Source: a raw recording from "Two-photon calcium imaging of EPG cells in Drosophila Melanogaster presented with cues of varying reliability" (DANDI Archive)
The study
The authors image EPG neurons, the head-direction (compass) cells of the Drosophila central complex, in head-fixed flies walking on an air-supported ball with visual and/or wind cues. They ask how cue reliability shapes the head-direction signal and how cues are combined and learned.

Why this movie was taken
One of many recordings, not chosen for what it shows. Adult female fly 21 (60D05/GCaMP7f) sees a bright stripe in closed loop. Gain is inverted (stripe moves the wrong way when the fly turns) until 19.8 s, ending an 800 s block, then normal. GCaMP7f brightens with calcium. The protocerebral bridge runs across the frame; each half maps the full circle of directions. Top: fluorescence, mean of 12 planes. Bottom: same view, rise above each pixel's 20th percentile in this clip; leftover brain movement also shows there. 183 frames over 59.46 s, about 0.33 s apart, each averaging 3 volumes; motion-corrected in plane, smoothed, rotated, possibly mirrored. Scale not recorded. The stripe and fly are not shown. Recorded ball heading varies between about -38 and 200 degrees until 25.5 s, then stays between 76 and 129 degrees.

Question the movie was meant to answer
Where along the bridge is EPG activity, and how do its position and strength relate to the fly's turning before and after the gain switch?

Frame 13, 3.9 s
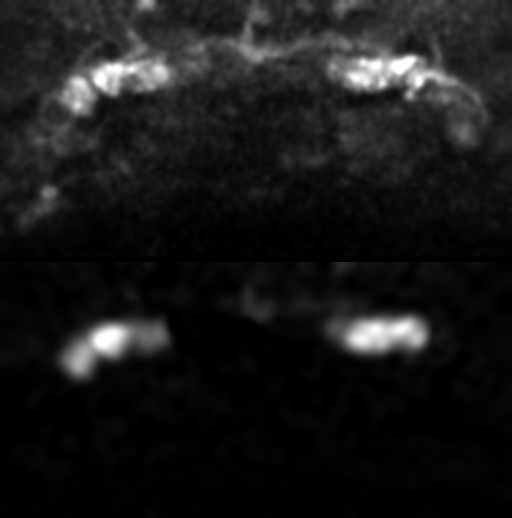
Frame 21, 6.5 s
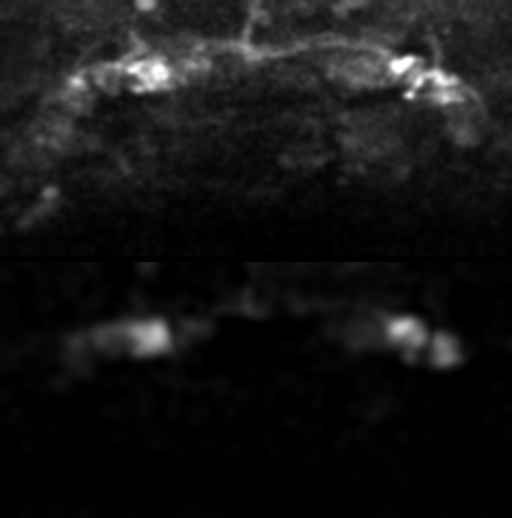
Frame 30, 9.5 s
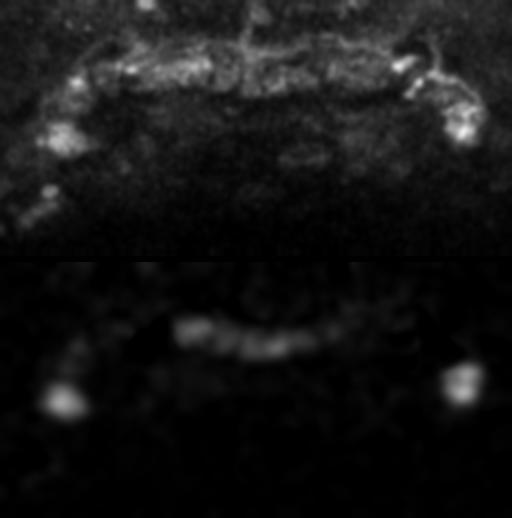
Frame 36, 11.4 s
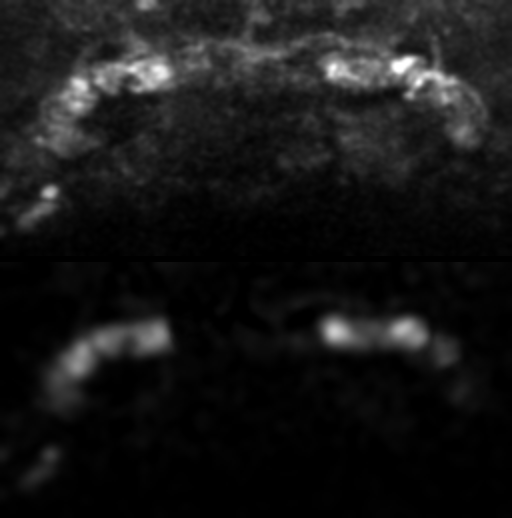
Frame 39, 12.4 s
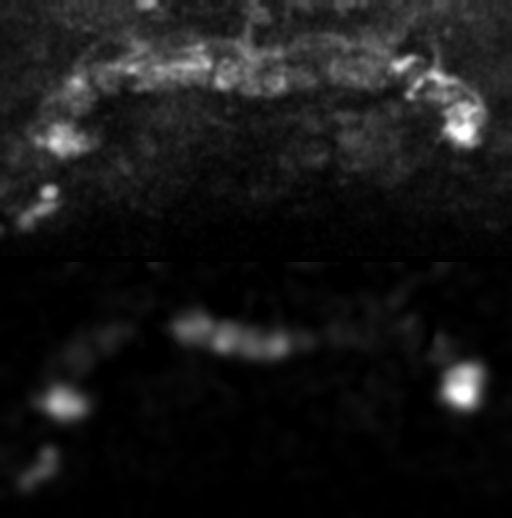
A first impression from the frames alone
The bump dissolves, re-forms about opposite, leaves and returns to the same site within three seconds. Frames: activity is broad at 8.5 s, spread over most of the bridge at 9.1 s, at the seam from 9.5 to 10.5 s, near the opposite side at 11.4 to 11.8 s, and back in nearly the same seam pattern at 12.4 s. The last move covers roughly half the ring in 0.7 s, while recorded heading differs by only 12 degrees between 10.5 and 12.0 s. Inference: the network may have switched between two competing heading estimates under conflicting gain, settling on a new offset of about 100 degrees. A large fast turn and return between heading samples could also do it.

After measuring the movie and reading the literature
Fly compass swings half around and back
In one fly, the brain's compass signal swept about half a circle and back within two seconds while the fly's heading, known only every 1.5 seconds, read nearly the same before and after; an unseen turn and an internal swing cannot be told apart in this clip.

What decides the cause is missing: yaw and stripe position between 8 and 13 s. What follows separates what is seen from what is guessed.

Seen, once in this movie: the compass bump moved from about 105 degrees of the map to the seam by 9.5 s, stayed until 10.5 s, swept to 107-120 by 11.4-11.8 s and was back near 300 at 12.4 s. Both halves of the bridge, decoded separately, and two other phase definitions show it. It is the only one of 39 heading intervals in this movie with a bump excursion over 60 degrees hidden between samples. In-plane motion, repeats and saturation do not explain it; focus movement was not testable. Averaging three volumes and slow calcium could make a fast-moving bump look dissolved, so a real collapse is not shown.

The bump passed through intermediate glomeruli on the way out and back: two glomeruli, one in each half, were brighter than in the frames on either side at 11.1 and 12.1 s. For the first move at 9.1 s that test was negative.

The simplest cause is an unseen turn and return, about 50% likely. The bump follows turning, not the stripe, over the inverted-gain samples (R 0.68 against 0.28), also with 9-12 s left out, and matched 5 of 5 large heading steps. But PCA phase hardly separates the signs (0.41 against 0.39), the samples after 9 s alone are not significant, and in those five steps the bump moved only half as far as the heading, so the turn might have to be near 320 degrees each way. Even at higher gain it must hold about 180-310 degrees per second, while saccades of freely walking flies average 15 degrees (PMC4205811). An internal swing therefore remains at about 35%.

The reader's switch between two estimates with a new offset is not established. The offset does rise by about 85 degrees near 9 s, but null models that keep slow drift produce as much (p 0.67-1.00). The excursion also misses the site predicted from the mean early offset.

Across six movies, heading changed by 20 degrees or less in 114 intervals; the bump left both end positions by over 90 degrees in three, one here and two in fly 25, both late in inverted gain. Fly 28 has a similar one under normal gain with heading changing by 34. That is too few to blame gain conflict.

The nearest paper opened, the source PMC12321575, reports unpredictable bumps early in inverted gain and later tracking. What is left as new is this one fast swing and return late in the block, with its cause open.

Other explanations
A. Internally driven swing of the compass without a matching turn, 35%. For: sampled heading nearly flat (16, 4); fly 25 shows two like it with heading changes of -1 and -3; the turn needed is large. Against: no yaw; the bump otherwise follows heading steps (5 of 5).
B. The reader's form, a switch between two stored estimates: part of A, about 10%. For: the bump returns to much the same place as before. Against: from the mean early offset the old-map site would be 192-204 deg, but it went to 107-120; the early offset itself ranged 163-233, and this test assumes gain 1. The return moves pass through intermediate glomeruli in 2 of 3 moves.
C. Stripe-driven move, about 10%. Against: stripe sign fits no better than shuffled with geometric phase; but PCA phase gives 0.39 (p = 0.08), so not excluded. The stripe is not shown.
D. Imaging or processing, under 5%: in-plane shift, saturation, repeats checked; focus movement was not testable in a 12-plane mean. Three-volume averaging (0.33 s) and slow calcium can make a moving bump look faint and broad, so 'dissolves' is not established: vector length falls with speed, r = -0.52. They cannot make the four-frame stay at the seam or the return.
E. For the offset change: ordinary wander, favoured; gain 1.5 reduces it to 64-68 deg.

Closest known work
Nearest: PMC12321575 (opened, passages). Same data set and inverted-gain block; reports unpredictable bump dynamics and later tracking of heading, in block-wide measures. Left as new: one described half-ring swing and return, late in the block, in this fly, cause unknown.
PMC5440168 (opened, passages): fly heading circuit integrates turns; cue jumps can reset the bump; P-EN velocity bandwidth 145 +/- 82 deg/s. No inverted gain.
PMC10060160 (opened, passages): mouse head-direction network resets fast or slowly after a 90 deg cue shift, and speed varies with network gain. Here no cue shift.
PMC9729112 (opened, passages): abrupt change of cue preference in a few single EPG cells after dopamine-neuron activation; bump offset was not rotated overall.
PMC4205811 (opened, passages): saccades of walking flies, average 15 deg in 100 ms; no brain imaging.
PMC11365315 (abstract only): ring model of conflicting gains.

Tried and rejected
Withdrawn from the first version: a real offset jump (does not survive drift-preserving nulls); 'several' glomeruli brighter than both ends (two, a4 and b5, and only in frames 35 and 38; a5 in frame 38 does not exceed both); and the claim that turns of the required size are seen elsewhere (sampled ones are smaller and the bump moved less than heading). PCA phase: weaker sign separation. Equal-glomerulus phase: agrees on sign (R 0.72 against 0.30) but the two halves differ at the seam, where right-half angles are poorly determined. Fly 25 before its switch fits the stripe sign instead (R 0.63, p = 0.006), and heading steps of 60 deg or more matched minus heading in only 2 of 6, so tracking of turns is not claimed for other flies.

